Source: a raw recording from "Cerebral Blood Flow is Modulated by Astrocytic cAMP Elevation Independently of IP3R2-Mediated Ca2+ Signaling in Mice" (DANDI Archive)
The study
The authors ask whether a rise in cAMP in astrocytes, which wrap the brain's blood vessels, changes vessel diameter, and whether this needs calcium release through the IP3 receptor type 2. In the test mice, cortical astrocytes express bPAC, an enzyme that makes cAMP under blue light.

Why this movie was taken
It is one of many recordings, from the control group compared with bPAC mice. Male C57BL/6j mouse, 11 weeks, ketamine-xylazine anaesthesia; somatosensory cortex from above, one-photon macroscope. Left: fluorescence of a red astrocytic calcium indicator (brighter when calcium rises); vessels are dark, single cells are not resolved. Right: smoothed brightness change from the first 14 s (mid-grey none, white brighter, black dimmer; -20% to +20%). Blood volume, movement and bleaching also alter brightness; motion and bleaching are uncorrected. A 25 ms blue-light pulse is expected at about 14 s, but its time is not stored or clearly visible here. The clip runs 0 to 89.4 s, 150 frames about 0.6 s apart, each averaging three raw frames; it is an excerpt of a longer recording. Spatial scale not recorded; orientation may be rotated or mirrored.

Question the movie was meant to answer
In a control mouse, does the astrocytic calcium signal or the appearance of the vessels change around the time of a brief blue-light pulse, and if so where and when?

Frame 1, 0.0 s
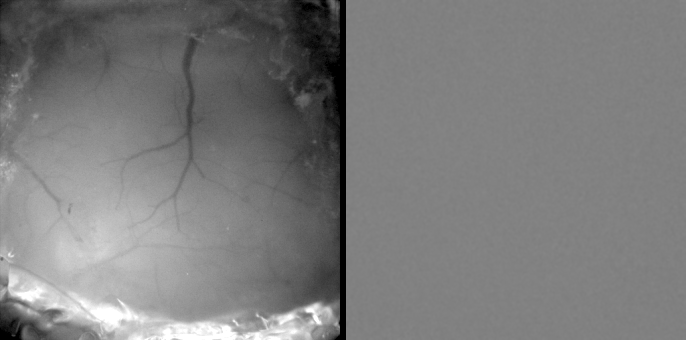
The system is the neurovascular unit of mouse somatosensory cortex: a sheet of astrocytes whose endfeet wrap the vessels, the smooth muscle and pericytes that set vessel diameter, and the neurons they supply. Known from other work, noradrenaline and other transmitters drive Gq receptors on astrocytes, IP3 opens IP3R2 on the endoplasmic reticulum, and the released calcium can spread across many cells. Astrocytes also make cAMP, and the study asks whether that second messenger alone can change vessel tone. This mouse belongs to the control group, presumably without bPAC, so the blue pulse should not raise cAMP; it tests for effects of light itself and for spontaneous activity.

At the start the cortex appears to be at rest. Indicator fluorescence fills the tissue as a diffuse glow pooled from many astrocytes, and a branching surface vessel tapers into finer branches, dark because blood carries no indicator and haemoglobin absorbs light. One frame cannot establish whether it is an artery or a vein. The change map is almost uniformly at zero, so astrocytic calcium and blood volume sit close to their pre-pulse average, with no local hotspot. Ketamine-xylazine probably contributes to this quiet, since anaesthesia suppresses astrocytic calcium and xylazine reduces noradrenaline release.

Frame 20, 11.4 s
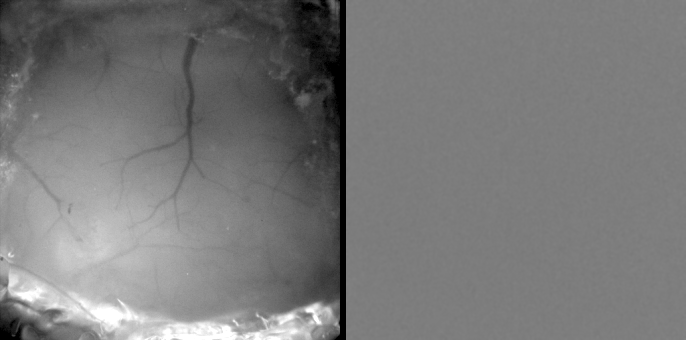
The astrocyte network stays at rest through the pre-pulse period. No patch of cortex brightens or dims against its surroundings, and no wave crosses the field, so there is no sign of synchronous IP3-driven calcium release across many astrocytes. Small events in single cells or endfeet could still occur, because they would be lost in this pooled signal. The change map is measured against this same period, which centres it near zero, but a transient lasting a few seconds should still stand out.

The surface vessel and its branches keep the same course and width, to within about 1% on the main trunk, so smooth-muscle tone is probably steady. The whole cortex dims by about 0.6 to 0.7%, and not evenly in time: most of the fall comes between about 8 and 11 s, before any pulse. Indicator bleaching probably supplies the slow trend, but a fall bunched into a few seconds also suggests a small change in blood volume, resting calcium or lamp output. Any later response must exceed this uneven drift.

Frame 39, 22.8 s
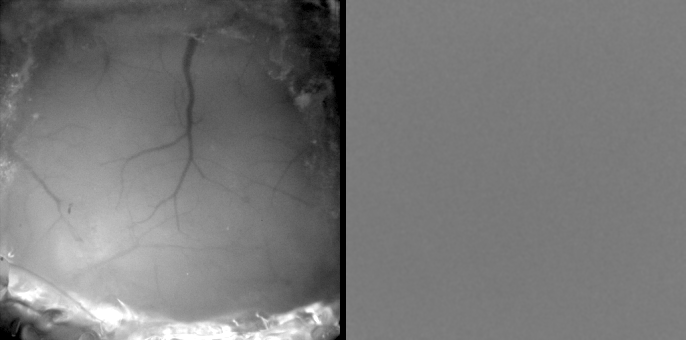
The astrocyte network and its vessels show no visible response across the expected pulse time. Between about 13 and 21 s, no patch of cortex brightens, no calcium wave spreads, and no perivascular signal appears along the surface vessel or its branches. The vessels keep their course, and the main trunk keeps its width to within about 1%, so there is no sign of a large change in smooth-muscle tone. In other work, two-second trains of blue light, and even single 100 ms pulses, dilated arterioles in mice without an introduced photoreceptor, without raising astrocytic calcium and above a threshold of about half a millijoule (PMC5290324). Nothing like that is visible here, perhaps because a 25 ms pulse delivers too little light, though its energy and delivery cannot be confirmed.

The cortex dims only slightly further, by about half a percent over the interval and without a step near 14 s; the fall begins to quicken only at about 22 s. Bleaching still fits the slow part best, and a small rise in blood volume could add to it. If this mouse lacks bPAC, astrocytic cAMP should not rise, and the quiet fits that. Slower responses, or events confined to single endfeet, remain possible.

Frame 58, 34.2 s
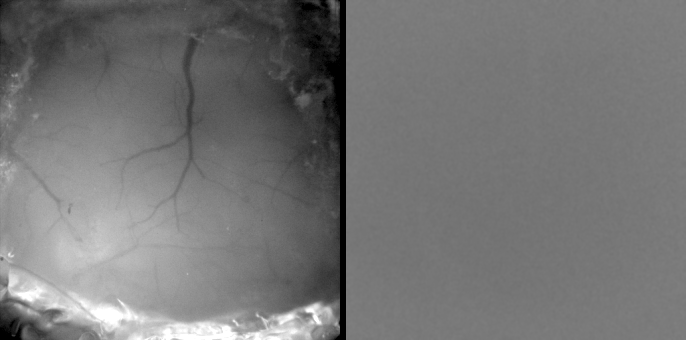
The astrocyte network and its vessels show no calcium response through about 20 s after the expected pulse. No patch of cortex brightens and no calcium wave appears. In other work, optogenetic Gq activation raised astrocytic calcium for about 30 s (PMC10487464), so a large, synchronous response should have shown by now.

The main event is a quicker dimming of the whole cortex, by about 0.7% between about 22 and 28 s, after which the decline slows again. A similar fall occurred before the expected pulse, which argues against an evoked response. Uneven bleaching or lamp output, or a small rise in blood volume, could cause it; the movie cannot separate them.

This interval also begins to test slower vascular effects. A dilating artery would push its absorbing blood column into neighbouring tissue and leave dim flanks along its course. None appears. Instead the main trunk begins to dim slightly less than the tissue beside it, by about 0.2% and below what a single frame shows clearly, while its width holds within about 1%. A vessel whose light contains proportionally less bleachable indicator would do this without any change in tone. A small patch in the bright tissue near the end of a side vessel also lags the dimming, by about 0.1%.

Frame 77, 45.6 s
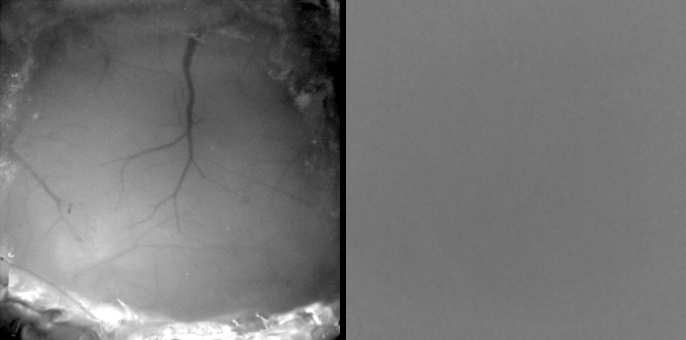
The astrocyte network and its vessels remain at rest to about 30 s after the expected pulse, with no patch of cortex brightening and no wave. This later window matters because cAMP acting through protein kinase A could change vessel tone over tens of seconds, more slowly than a calcium transient. The main trunk holds its width to within about 1%, so no large, slow tone change is visible, as expected if this control lacks bPAC. The trunk still dims about 0.2% less than the tissue beside it, without dark flanks or clear narrowing. That fits blood-filled tissue holding less bleachable indicator better than constriction.

Spontaneous vasomotion, the roughly 0.1 Hz rhythm of arteriolar smooth muscle known from other work, would have had time for about one cycle here. No such swing stands out in the trunk's width, although a small one could be hidden in this signal.

The broad dimming, still a little stronger centrally than toward the edges, deepens by only about 0.2%. Slow bleaching remains the likeliest cause, with a small blood-volume contribution possible. The small bright patch near the end of the side vessel lags this decline by 0.15 to 0.2%, slowly and in place, unlike a brief calcium transient.

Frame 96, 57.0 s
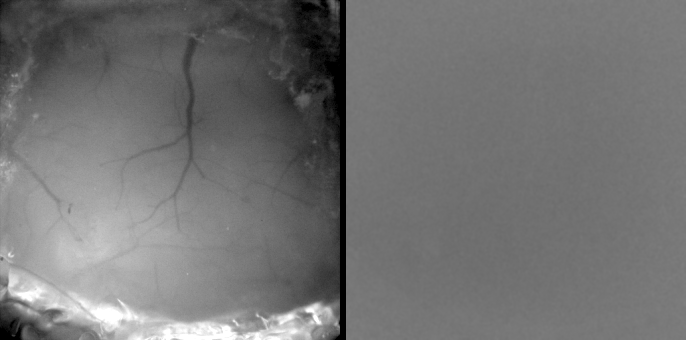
The astrocyte network and its vessels show no visible response through about 43 s after the expected pulse. No patch of cortex brightens and no wave crosses the field, so there is still no sign of synchronous calcium release across many astrocytes. The main trunk keeps its width to within about 1%, so a large, delayed change in smooth-muscle tone is unlikely. Its faint lighter trace on the change map has grown to about a quarter of a percent, with no dark flanks, and the small patch near the side vessel's end lags the dimming by about 0.2%.

The broad dimming deepens by about 0.4% and stays strongest in the brighter, central cortex. A steady unbleachable background would lower the percentage change in dim places, including over blood, and so could give both this pattern and the vessel trace; even lamp drift could then look uneven. The bright margin of the window argues against lamp drift alone, because it has dimmed by little more than half as much as the cortex. Most likely the indicator bleaches, with slow changes in capillary blood volume or resting calcium still possible. No recovery follows, which does not suggest a pulse-evoked response.

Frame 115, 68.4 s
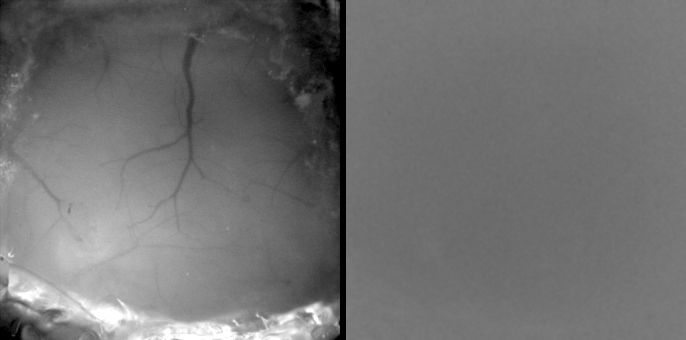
The astrocyte network and its vessels stay quiet to about 54 s after the expected pulse: no calcium wave crosses the cortex, and the main trunk keeps its width to within about 1.5%. A large, late change in astrocytic calcium or smooth-muscle tone is therefore unlikely. The trunk's lighter trace, now about 0.2 to 0.3% and just discernible near 66 s, lies over the blood column without dark flanks. Less bleachable indicator in that light explains it without constriction.

The small patch in the brightest tissue near the end of a side vessel has now dimmed 0.25 to 0.3% less than the cortex around it and is visible in single frames. It grows slowly without spreading or falling back, which fits poorly with a typical astrocytic calcium transient. Slower bleaching there or slightly less local blood could explain it, although a small, sustained calcium difference cannot be excluded. Movement is unlikely, because the tissue has not shifted measurably.

The broad dimming deepens by about half a percent, about half of it between 61 and 65 s. This short quickening resembles those before and after the expected pulse, so it probably belongs to the background drift.

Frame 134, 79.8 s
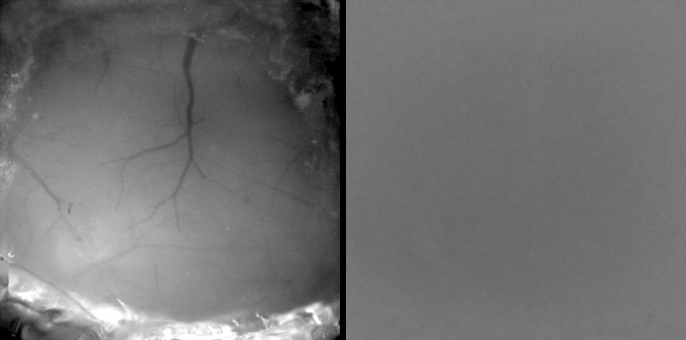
The astrocyte network and its vessels still show no visible response, now about 66 s after the expected pulse. No calcium wave crosses the cortex. The lighter trace over the main trunk reaches about a third of a percent by the end of this interval, after a brief weakening near 70 s, and is now faintly visible on the change map. The trunk's measured width stays within about 1.5% of its starting value. A light-fading background shared with the tissue would be diluted over blood, where less of the light comes from bleachable indicator, and this accounts for the trace about as well as its size requires. It is not evidence of constriction.

The small patch of bright tissue near the end of the side vessel remains about 0.3% less dimmed than its surroundings. It stays in place without spreading. Its slow, sustained course favours a local difference in bleaching or blood volume over a brief calcium transient, although sustained calcium cannot be excluded. The broad dimming has deepened by only about 0.1%.

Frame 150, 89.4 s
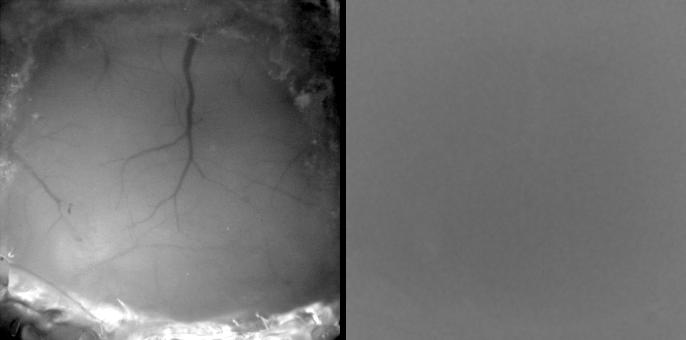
The astrocyte network and its vessels end the clip without a visible response through about 75 s after the expected pulse. No calcium wave crosses the cortex, and the main trunk's width has changed by no more than about 1.5%, too little and too gradual to read as a pulse-evoked change in tone. The lighter trace along the trunk persists at about 0.3%, with no dark flanks. It built up with the dimming, as expected where blood leaves less bleachable indicator in the light, which weakens any reading of it as constriction. The small patch near the end of the side vessel persists at about 0.3% without spreading, still favouring a slow local difference over a calcium transient. The broad dimming reaches about 3%, most likely bleaching.

For this control, then, neither astrocytic calcium nor vessel appearance shows a response around the pulse. If the mouse lacks bPAC and the pulse was delivered, light alone evoked no large response. Small endfoot events or diameter changes of about 1% could still be hidden, and one recording cannot test cAMP's effect or its dependence on IP3R2.

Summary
Astrocytes wrap cortical vessels with endfeet. In other work, transmitters acting through IP3 and IP3R2 release calcium in these cells, and cAMP is a second messenger that may also alter vessel tone. Smooth muscle and pericytes set the vessel diameter. This control mouse presumably lacks bPAC, so blue light should not raise astrocytic cAMP.

From 0 to about 14 s the cortex rested, with no wave or hotspot of calcium. Across the expected pulse and on to 89.4 s, no patch brightened transiently, and the vessels kept their course, with the main trunk's width steady to about 1.5%. The tissue signal fell by about 3%, most in the brighter, central cortex and without a step near 14 s, most likely from indicator bleaching. The fall was uneven, quickening at about 8 to 11, 22 to 28 and 61 to 65 s. Two slow features built up with it, each reaching about 0.3%: a lighter trace over the main trunk from about 30 s, and a small patch near the end of a side vessel that dimmed less than its surroundings, measurable from about 30 s and visible in single frames by about 57 to 68 s. Anaesthesia probably contributed to the quiet.

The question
No: neither astrocytic calcium nor vessel appearance shows a response around the expected pulse. The 0.0 and 22.8 s frames bracket it and show the same vessels, with only slight, broad dimming on the change map. The 45.6, 68.4 and 89.4 s frames extend this to about 75 s afterwards, adding only slow drift and the weak, gradual features, none timed to the pulse. The quickest dimming begins about 8 s after it, but a similar fall precedes the pulse, and other controls show such falls at other times. By contrast, a bPAC mouse recorded in the same way brightens by more than 25% by about 20 s.

The movie answers the question partly. It argues against a large, widespread calcium response or an obvious diameter change. It cannot exclude endfoot events or very small diameter changes, and pulse delivery is unconfirmed. One control cannot show what cAMP does or whether IP3R2 is needed.

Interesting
1. The small patch near the side vessel's end slowly keeps slightly more signal than its neighbours. Another recording of the same mouse shows it in the same place, so it is probably a fixed local difference in bleaching. Less local blood or sustained calcium is possible; movement is unlikely, because the tissue barely shifts. I am confident it is present and unsure of its cause. A calcium-insensitive fluorophore and two-photon imaging there could separate these.

2. The brighter, central cortex dims most. Bleaching over a steady unbleachable background, or stronger excitation there, would explain this, but rising capillary blood volume or falling resting calcium could contribute, especially to the short quickenings. I am confident of the pattern and moderately confident of bleaching. Recordings without blue light at several excitation powers, plus reflectance imaging of haemoglobin, would test it.

3. The main trunk gains a lighter trace as the tissue dims. Two other recordings of this mouse show the same trace, and the trunk follows the same relation between brightness and dimming as the tissue beside it. I am confident the trace is real and fairly confident it reflects less bleachable indicator in light from over the blood rather than narrowing. Line-scan diameter measurements in repeated trials, with and without the pulse, would test it.

